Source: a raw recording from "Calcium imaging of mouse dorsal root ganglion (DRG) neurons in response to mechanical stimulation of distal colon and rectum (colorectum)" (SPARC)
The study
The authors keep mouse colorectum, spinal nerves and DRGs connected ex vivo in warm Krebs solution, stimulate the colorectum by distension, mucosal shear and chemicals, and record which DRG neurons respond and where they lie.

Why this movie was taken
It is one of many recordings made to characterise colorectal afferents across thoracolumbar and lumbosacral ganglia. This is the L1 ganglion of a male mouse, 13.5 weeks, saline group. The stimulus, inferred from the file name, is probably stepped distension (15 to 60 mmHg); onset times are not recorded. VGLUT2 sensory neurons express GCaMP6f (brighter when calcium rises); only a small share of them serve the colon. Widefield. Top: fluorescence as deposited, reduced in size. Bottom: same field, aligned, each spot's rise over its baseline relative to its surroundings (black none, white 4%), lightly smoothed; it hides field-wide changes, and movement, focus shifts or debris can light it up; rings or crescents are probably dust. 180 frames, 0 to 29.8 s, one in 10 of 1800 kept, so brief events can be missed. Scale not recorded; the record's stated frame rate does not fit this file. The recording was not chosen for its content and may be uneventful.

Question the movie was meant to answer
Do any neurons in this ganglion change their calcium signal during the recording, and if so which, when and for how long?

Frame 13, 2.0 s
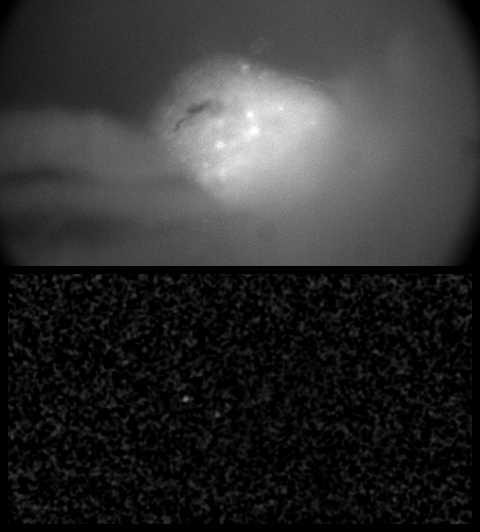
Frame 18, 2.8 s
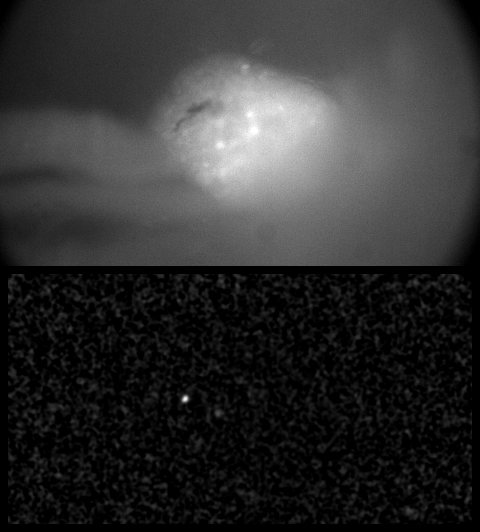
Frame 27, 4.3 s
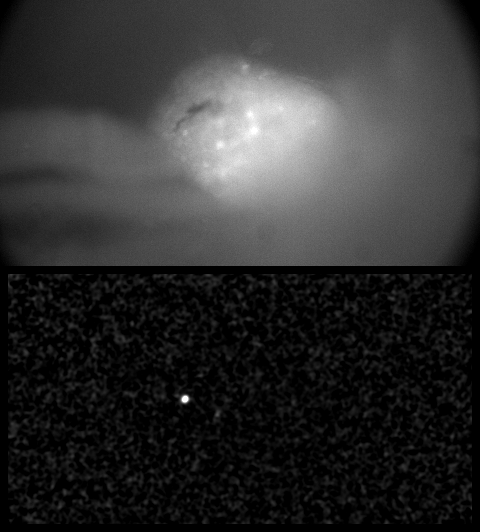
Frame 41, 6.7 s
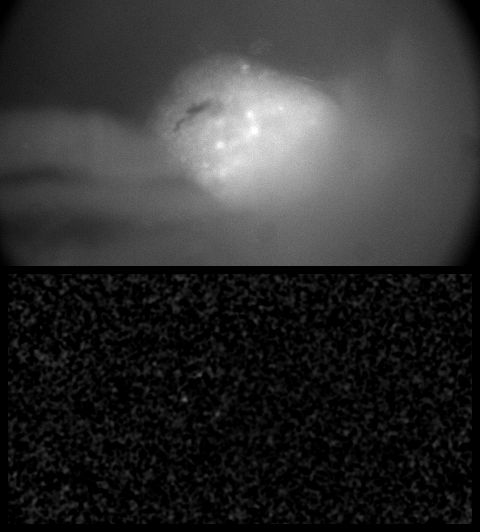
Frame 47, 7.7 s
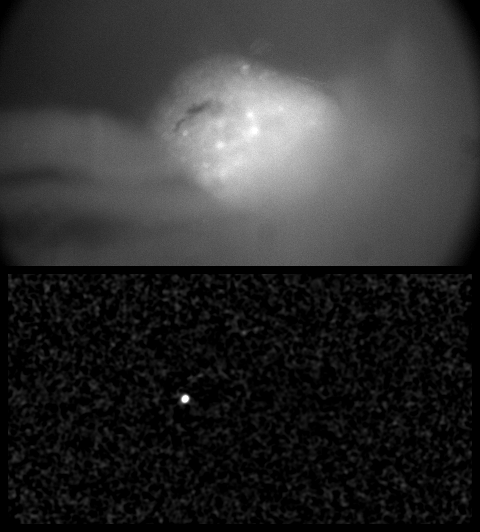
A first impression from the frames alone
One neuron goes from isolated episodes to three dense bouts, then to rare single episodes. Seen: brief episodes at about 0.3 and 1.3 s, then bouts at about 2.8-6.7, 7.2-9.5 and 10.2-12.3 s. After these only two isolated episodes follow, at about 17.2 and 24.5 s. The bouts shorten (about 4, 2.3 and 2.1 s), so activity waxes and wanes over about 12 s and then stays sparse. Established: a stretch-sensitive afferent can adapt during, or stop after, a stimulus, and some DRG neurons fire irregular bursts without input. Inference: the envelope could be one stimulus period or ongoing activity. My notes record irregular bouts from a soma at the same place in a recording labelled as mucosal shear, which makes stimulus-independent firing a real alternative in this saline-group animal.

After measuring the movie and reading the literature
One sensory neuron fires irregularly, not simply with stretch
One mouse sensory neuron fired in clusters that faded over about 12 seconds, and because 5 of its 12 clear rises fell outside the gut-stretch steps inferred from tissue movement, and it stayed silent in another stretch recording, simple stretch drive is unlikely, although its cause is untested.

What drives this neuron was not tested: there is no pressure log, unstimulated recording or nerve block. What follows concerns one cell in one ganglion.

A single cell body beside the dark streak really does turn on and off. Its raw soma-to-surround ratio rises 5-15% at the times the first reader gave, while 150 of 150 control sites stay below 2.2%. The footprint is compact and isolated events decay in 0.5-0.7 s, as expected of GCaMP6f. Because this is in the raw panel, the derived panel's processing did not create it; keeping one frame in 10 can merge spikes. Activity fades: 11 of 13 resolved peaks precede 12.5 s, but 'three bouts' is no more regular than a random train with falling rate.

The tissue offers a substitute for the pressure log. The ganglion shifts in blocks of nearly 5 s every 6.5 s, and the other distension movie shows the same pattern 2.3 s earlier. The published protocol uses 5-s steps of 15, 30, 45 and 60 mmHg, so I read the blocks as those steps; the first is faint. On this clock 7 of 12 onsets fall inside steps, about the 7.7 expected from time alone; 5 fall before step 1 or in the gap after it, and onsets per step decline, 3, 2, 1, 1.

Some measurements point the other way. Every step contains an onset, both late events fall in steps, and first-onset latency lengthens from 0.93 to 3.17 s. My test for locking is not significant, but would miss even perfect locking about half the time, so it proves little.

The more telling evidence is the lyr1_1 distension: the soma is silent although as visible as in lyr1_2, where it reaches 10.9%, and an injected 3.7% transient would be found in 97% of trials. In shear, it fires in 2 of 2 movies. In lyr2_3 it fires more after flow-related movement ends (0.88 against 0.57 onsets per second); in lyr1_2 it is slightly the reverse (0.18 against 0.26).

Ongoing or ectopic firing remains the best reading, at about 60%. Weak stretch modulation on top of it, or after-discharge from earlier flow, stay open; simple stretch drive is unlikely.

The source paper's text describes evoked responses and does not discuss ongoing activity. The nearest paper opened, PMC11017743, already reports spontaneous activity in some neurons of saline controls, and PMC6529466 shows rapid onset after nearby nerve injury, so cutting during dissection is a plausible, untested cause. What is new is one more example, and a caution: such a cell could be scored as mechanosensitive.

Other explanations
(1) Ongoing activity with some weak stretch modulation: about 10%. For: onsets in 4 of 4 steps, late 2 of 2 in steps. Against: 0 events in lyr1_1 at the same inferred steps. (2) Plain low-threshold distension afferent that adapts: about 6%. For: bout 1 lies within step 1. Against: 5 of 12 onsets outside steps, silence in lyr1_1, fewer onsets at higher steps. (3) Mucosal/flow afferent with after-discharge from earlier shear: about 12%. For: active in 2 of 2 shear movies; the only silent one has the earliest file number; in lyr1_2, 6 of 7 onsets are within the movement period (0.26/s v 0.18/s after). Against: lyr2_3 fires more after it (0.88 v 0.57/s), long pauses within flow; flow times are inferred from movement. (4) Drive from gut contraction, mesentery or other attached tissue: about 9%; no gut view, not testable. (5) Push from the dark streak (vessel or pigment) beside the cell: about 1%; streak residual movement up to 0.4 px, correlation with soma 0.16 or less in the main movie but 0.34 in lyr1_2 and -0.36 in silent lyr1_1. (6) Artefact of movement, focus, debris or light: under 2%; compact footprint, calcium-like decay, same anatomical place within about 1.7 px across movies.

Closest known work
Nearest: PMC11017743 (opened, selected passages): in vivo GCaMP6s imaging of L4 DRG; spontaneous activity identified by nerve lidocaine; 7.9% of neurons called active by its algorithm in saline-injected controls. Same: irregular activity in single DRG neurons, control animals included. Differs: in vivo, somatic L4, has the block control that is missing here. Left as new: only that one neuron in the ex vivo colorectum-L1 preparation does so. PMC6529466 (opened, selected passages): cutting L5 made 14 of 17 recorded C neurons in uninjured L4 fire within minutes in rats; baseline 0 of 288 cells by calcium imaging in mice. It makes dissection injury plausible here, and argues that such firing is not common without injury. PMC12140901 (opened, selected passages): vessel-driven clustered firing only after nerve injury; here one cell, and no streak link. PMC6513768 (opened): same group's earlier preparation, evoked responses. PMC6288476 (opened, selected passages): splanchnic muscular afferents adapt faster than pelvic ones.

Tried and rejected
Three bouts as a distinct pattern. Significance test for step locking: not significant by three variants (P = 0.68-0.77) but low power, so not used as evidence. Search for step-locked sites here as positive control: best sites lay at edges of the dark streak and bright cells, about 1% changes, probably movement. S1 movie: sites change in blocks of about the expected length, some possibly movement, so only a weak control. Second cell at (83,284) in lyr1_1, 7.5% at 9-14.7 s, spanning a gap: shows the measurement sees a cell in the silent movie. Step effect on the soma in lyr1_1: 0.008% (P = 0.39). The circular-shift P printed for lyr1_1 in a check has no events and is meaningless.

